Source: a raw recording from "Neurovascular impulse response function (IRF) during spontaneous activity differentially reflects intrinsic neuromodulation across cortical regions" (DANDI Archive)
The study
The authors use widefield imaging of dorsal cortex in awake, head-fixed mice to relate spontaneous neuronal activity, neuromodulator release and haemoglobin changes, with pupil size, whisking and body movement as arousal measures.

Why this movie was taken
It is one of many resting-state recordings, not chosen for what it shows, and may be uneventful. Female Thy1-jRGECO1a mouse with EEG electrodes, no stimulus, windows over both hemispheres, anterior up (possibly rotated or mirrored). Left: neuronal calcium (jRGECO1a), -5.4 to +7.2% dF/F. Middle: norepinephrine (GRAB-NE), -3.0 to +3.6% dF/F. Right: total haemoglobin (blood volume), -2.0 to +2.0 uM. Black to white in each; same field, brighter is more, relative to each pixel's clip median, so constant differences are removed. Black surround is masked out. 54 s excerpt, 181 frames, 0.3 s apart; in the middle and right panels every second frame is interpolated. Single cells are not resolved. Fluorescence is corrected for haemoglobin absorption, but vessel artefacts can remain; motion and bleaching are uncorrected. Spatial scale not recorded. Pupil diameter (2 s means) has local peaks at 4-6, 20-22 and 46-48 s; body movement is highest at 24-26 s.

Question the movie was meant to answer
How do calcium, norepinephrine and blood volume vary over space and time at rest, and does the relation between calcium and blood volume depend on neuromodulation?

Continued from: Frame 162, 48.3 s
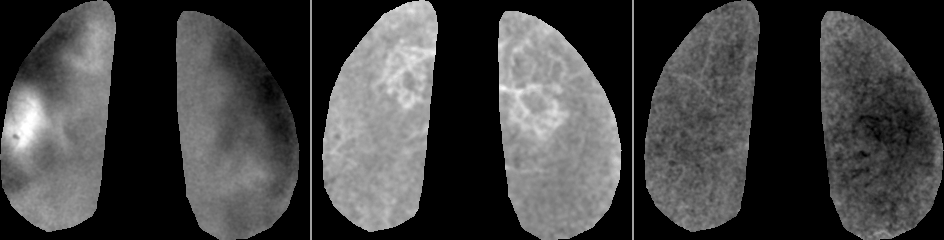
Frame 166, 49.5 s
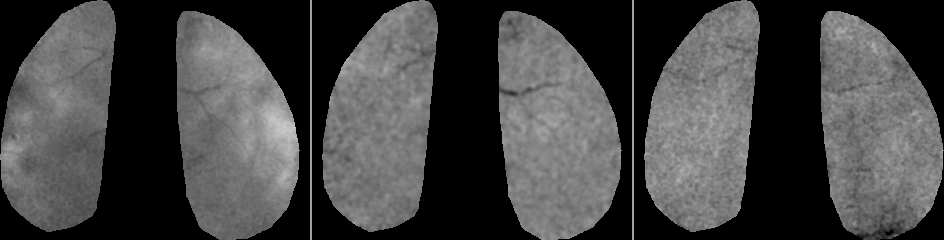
Cortical activity passes from one hemisphere's lateral burst to the other's lateral cortex, while blood volume rebounds and the GRAB-NE rise ends. The burst collapses by 48.6 s, as medial parietal neurons become modestly active bilaterally. Posterolateral foci then appear in the opposite hemisphere, small foci fire along both lateral edges by 49.2 s, and by 49.5 s the lateral strip that was silent at 48.3 s fires more strongly than its partner. The paired domains thus share input, but either side can lead.

Blood volume bottoms at 48.6 s and refills within about 0.6 s, except posteriorly in one hemisphere. The refilling is too broad to be the burst's lagged response; released constriction could contribute.

GRAB-NE is still about 1% above its median at 49.2 s, over most cortex, although blood volume has already returned. It therefore does not simply mirror blood volume, which keeps a true, cortex-wide norepinephrine rise plausible; the frontomedial islands are only its usual high-gain spots. Yet the signal is fading abruptly by 49.5 s, fast for norepinephrine clearance, and midline vessels turn dark in all three signals, implicating motion besides haemoglobin residue.

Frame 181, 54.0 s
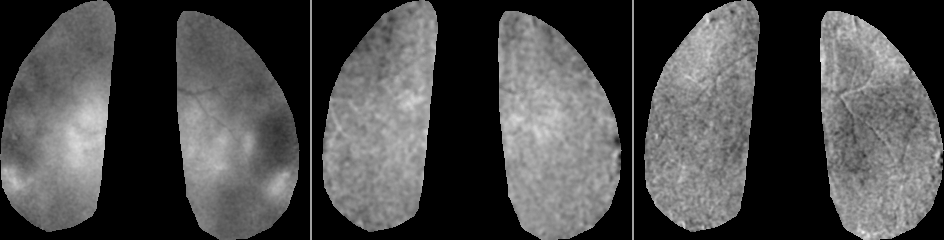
Neurons move from one-sided lateral firing through strong paired lateral and frontolateral bursts into a medial wave. One hemisphere's lateral cortex, most active at 50.1 s, falls silent by 51.0 s. At 52.2 s lateral domains fire together on both sides, much more strongly in one hemisphere, and remain as compact foci at 52.5 s. At 52.8 s frontolateral neurons burst on both sides, reaching the highest anterolateral calcium of the recording. By 53.1 s lateral cortex is deeply silent bilaterally, consistent with a shared down-state or inhibition after firing, and medial parietal neurons are active from 53.4 s to the end.

Blood volume swings from low at 50.4–51.0 s to high at 51.6 s and low again at 52.8 s, too fast and widespread for a local response; a systemic rhythm, perhaps aliased breathing, could contribute. At 53.4 s it is lowest in medial parietal cortex but better preserved laterally, where the paired bursts may be supporting dilation. The medial wave's lagged filling would fall largely after the recording.

GRAB-NE stays modestly raised, about 0.6–0.8% from 52.8 s, with its usual frontomedial islands. Without a reported pupil peak, this argues against reading every such rise as arousal-linked release, and flaring vessels still implicate haemoglobin residue.

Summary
Excitatory neurons, noradrenergic axons and vessels share this cortex. Firing normally dilates arterioles about a second later, while norepinephrine can constrict them. Lateral, probably somatosensory, and anterolateral domains fired in brief bursts, sometimes on one side (22.2 s) and sometimes in mirrored pairs (30.6, 38.4, 52.2 s). Medial parietal cortex joined bilateral waves near 5, 18–21, 25, 45–47 and 54 s, probably through callosal or thalamic drive.

Parietal vessels filled within about a second of strong medial activity at 5–6, 18.6–19.2 and 45.9–46.2 s. Lateral bursts also moved local blood volume, but with roughly a third to a half of the medial gain, so most were hidden beneath swings across both hemispheres; sustained firing at 30.6–32.1 s gave the clearest example.

GRAB-NE rose mainly as one cortex-wide signal with a fixed frontomedial pattern, probably sensor expression. It was highest at 20.4–24.0 s and raised at 47.4–49.2 s, near or just after pupil peaks. The strongest body movement, at 24–26 s, brought no clear surge.

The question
Partly. Calcium varies fastest and most regionally. Blood volume combines a local response with large bilateral swings. With each hemisphere's mean removed, blood volume follows local calcium after 0.6–1.2 s in medial parietal (correlation 0.65–0.84), lateral (0.65–0.71) and anterolateral cortex (0.42–0.54), well above time-shifted controls. Hemisphere-wide calcium does not predict hemisphere-wide blood volume.

Whether norepinephrine alters this relation stays open. GRAB-NE and blood volume oppose each other (correlation -0.56, no lag), which fits constriction or haemoglobin residue. In favour of release, GRAB-NE climbed before the main vascular fall at 20.4–22.2 s and stayed high after refilling at 49.2 s, and noradrenergic axons elsewhere share a broad arousal signal (PMC10238096). Against it, a mutant sensor in one control mouse also followed the pupil (correlation 0.85), and widefield GRAB-NE1m responses have been found similar to GFP's (PMC12119086). Local coupling persisted whether GRAB-NE was high or low (0.12 against 0.17 uM per % calcium), a difference too small to resolve in 54 s.

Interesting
1. The hemispheres mirror each other most in medial parietal cortex (calcium correlation 0.94), then anterolateral (0.80), and least in lateral cortex (0.55). Anterolateral and lateral neurons usually rise and fall together, with striking exceptions (30.3, 32.1, 33.0 s). I am confident of this ranking here, not its cause; weaker callosal links or one-sided sensory input could explain it. Silencing callosal axons, with whisker and paw tracking, would test it.

2. Blood volume reaches broad highs about every 4 s (29.4, 33.0, 37.8, 41.4, 45.0 s). Vasomotion, blood pressure or aliased breathing could drive this. I am confident of the swings, less of their rhythm, because blood volume was sampled only every 0.6 s. Faster imaging with respiration and pressure recordings would separate these causes.

3. Medial parietal cortex of one hemisphere empties repeatedly (31, 34–37, 42–44 s) without an equally clear calcium low or local GRAB-NE rise. At 31 and 42–44 s its lateral neighbour was filling or staying full after firing, so blood may be redirected; a post-dilation undershoot or a window effect could also explain it. I am fairly sure it recurs here, unsure why. Flow imaging and sensory-evoked responses on both sides would test whether it is stable and vascular.

